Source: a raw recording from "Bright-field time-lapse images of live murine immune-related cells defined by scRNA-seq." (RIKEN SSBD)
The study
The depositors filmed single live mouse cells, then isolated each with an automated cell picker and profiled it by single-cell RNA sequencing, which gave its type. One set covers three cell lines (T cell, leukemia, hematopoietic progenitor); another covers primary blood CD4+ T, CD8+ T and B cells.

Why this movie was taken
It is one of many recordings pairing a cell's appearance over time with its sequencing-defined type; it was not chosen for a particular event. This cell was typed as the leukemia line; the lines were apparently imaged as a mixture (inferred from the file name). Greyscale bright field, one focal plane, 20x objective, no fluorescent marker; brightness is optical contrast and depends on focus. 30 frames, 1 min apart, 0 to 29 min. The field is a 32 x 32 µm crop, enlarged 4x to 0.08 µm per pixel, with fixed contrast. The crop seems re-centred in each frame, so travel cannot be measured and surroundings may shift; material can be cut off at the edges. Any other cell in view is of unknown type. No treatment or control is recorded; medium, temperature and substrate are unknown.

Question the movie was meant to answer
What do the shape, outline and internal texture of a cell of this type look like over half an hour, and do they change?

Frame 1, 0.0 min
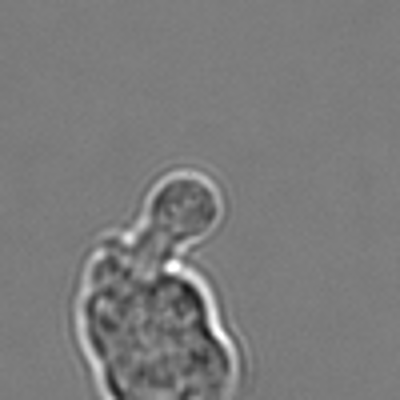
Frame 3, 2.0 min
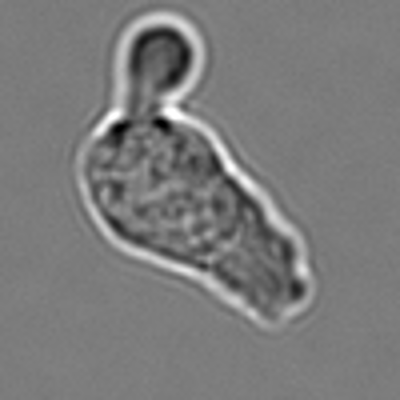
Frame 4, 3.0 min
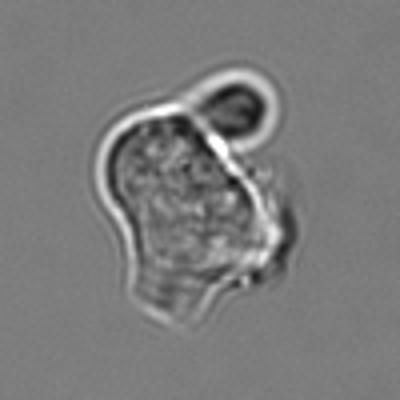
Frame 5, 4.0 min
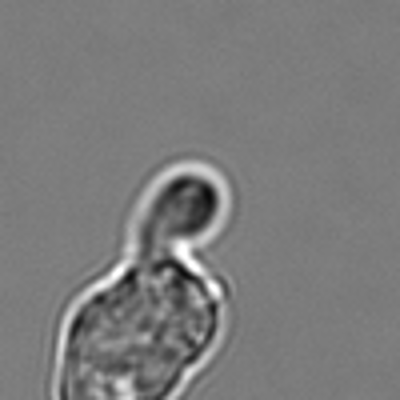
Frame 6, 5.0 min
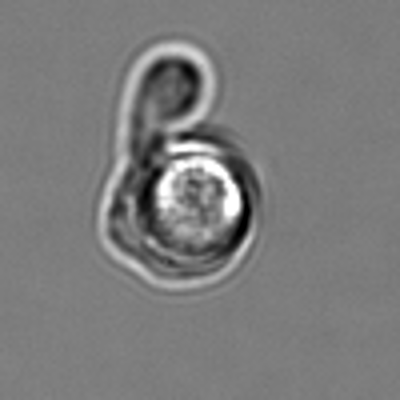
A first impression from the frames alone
The tail keeps a nearly constant size while the rest of the cell is rebuilt every minute. Seen: the knob stays about 5-6 µm wide, usually on a neck of about 3 µm. Over the same 29 min the body rounds, stretches, turns crosswise and changes fronts. The knob neither drains nor detaches, even when granular cytoplasm runs openly through the neck (17, 25, 26 min). Known: migrating leukocytes carry uropods, and blebs usually retract within a minute or two. Inference: something must hold the knob's volume steady although its contents seem connected to a body under changing tension. Candidates are a contractile or septin-like collar, a stiff ezrin-linked cortex, or a solid-like organelle packing. The size stability is the unexplained part, not the presence of a tail.

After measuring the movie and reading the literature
A leukemia cell's tail knob keeps its width
In two of four filmed mouse leukemia cells, a round knob at the tail kept its width to within about 3-5 percent for half an hour while the rest of the cell kept changing shape; why it does so was not tested.

What would explain this knob was not tested: no dye exchange, no volume imaging, no markers and no inhibitors exist for these films. What can be shown is its width.

A migrating leukocyte often drags a rear tail, the uropod. In this leukemia-line cell the tail is a round knob on a neck. In 28 of 30 frames with a traceable edge the knob is 4.8 um wide at its inner edge with 3.1% variation, or 5.9 um at its halo with 4.1%, without trend over 29 min. Two frames failed on contrast; a second trace reads them at 5.2 and 5.4 um. Some of the scatter is focus, since the halo widens by about 0.4 um out of focus. The body rounds, stretches and turns meanwhile, though only nine frames show it whole, and they cannot show that knob and body size are independent.

Width stability occurs in two of four leukemia-line cells. plate3_5 keeps a knob throughout, with 4.2% (halo) or 5.1% (inner edge) variation. The other two go against a general rule: in plate12_9 the tail widens and merges with the body, and in plate14_40 a rear knob forms and is gone by the end. One T-line and one progenitor-line cell show no tail.

Could the imaging produce it? A single projection hides height, the halo sets the edge, and native pixels are 0.32 um, so a volume change of about 10% could pass unseen. The width tracer does register change in plate12_9 (11.8% against 6.1% here), but that tail tapers and is not a matched knob.

The ordinary reading is a persistent uropod. Cytoplasmic texture looks continuous through the neck, which argues against an attached fragment without excluding one. The nearest paper opened, PMC2808253, shows stable uropods in leukemic T cells, dependent on microtubule and Rho/ROCK balance; a review describes ezrin-rich uropod-like rears in blebbing cells, and the original on a 'rigid' one could not be opened. What is left as new is a width series for two cells.

The first reader inferred that something must hold the volume steady. That does not follow: slow flow through the neck, sampled once a minute, would look the same. I first took a more variable neck as evidence against a collar. After matching focus the neck varies by 6.1% and the knob by about 2.5%, and their absolute scatter is not distinguishable, so cortex, contents, collar and no control at all remain open. Next: volume imaging, bleaching across the neck, and ezrin and myosin markers.

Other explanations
Identity: (1) separate attached cell, midbody remnant or apoptotic body, about 8%: against, continuous texture and outline at the neck; not excluded, since overlap in projection could mimic continuity. (2) Long-lived bleb with rebuilt cortex, about 7%: blebs usually retract within minutes (established knowledge), this lasted at least 29 min; markers are needed. Cause: (3) nothing regulates size, flow through the neck is slow and short pressure swings average out at 1 frame/min: not excluded. (4) organelle packing: not excluded. (5) septin or myosin collar: my first argument against it, that the neck varies about three times as much as the knob, did not survive matched focus, so it is not excluded. Artefact: (6) halo-defined edges and a 0.32 um native pixel hide small changes and a single projection hides height changes; this limits precision. It did not by itself create the constancy, since the same width tracer gives CV 11.8% on plate12_9, though that cell has a tapered tail, not a knob, so it is a control for the tracer rather than a matched structure.

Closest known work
Nearest paper opened: PMC2808253 (passages). CCRF-CEM leukemic T cells on ICAM-1 keep a stable uropod, lost with nocodazole and restored by ROCK inhibition, filmed over 30 min. Same: persistent tail in a moving leukemia cell, blebbing as the alternative. Differs: human cells with chemokine, molecular tests; no knob-size series in the passages read. What is left as new: only the width-against-time numbers for two cells.
PMC5423224 (passages): review, small unstable blebs over the cell except at the rear, where an ezrin-rich uropod-like structure sits. It cites Lorentzen et al. 2011 J Cell Sci, whose title calls it 'rigid' (title seen; paper NOT opened; it may contain size or persistence data).
PMC3619129 (passages): active ezrin promotes uropods; cites work in which it increased uropod size. Differs: no knob-size series over time in the passages read.
PMC9763939 (passages): B-leukemia lines with pronounced uropods containing endocytic vesicles.
PMC7010256 (passages): polarized CLL cells with uropods.
PMC4328143 (passages): stable-bleb cells hold an invariant balloon shape by cortical flow, but at the front.
PMC9337749 (passages): bleb review, citation only.
PMC10557721 (listed a check, not opened): septins in T-cell migration. PMC4982870: not available.

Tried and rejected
Tail area by morphological opening: failed (zero in 22/30 main frames where the knob is plain), discarded. Constriction ratio from the outer mask: failed its positive control (0/30 in plate3_5, where necks are plain), discarded. 'Neck varies three times as much as the knob, so not a collar': withdrawn; with focus matched the neck CV is 6.1% and the absolute sd ratio interval includes 1. Independence of knob and body size: 9 frames, not decidable. Knob as an anchor fixed to the dish: the crop locks to the knob, untestable. Hand-mirror and knob-tail time-lapse searches found no closer paper.

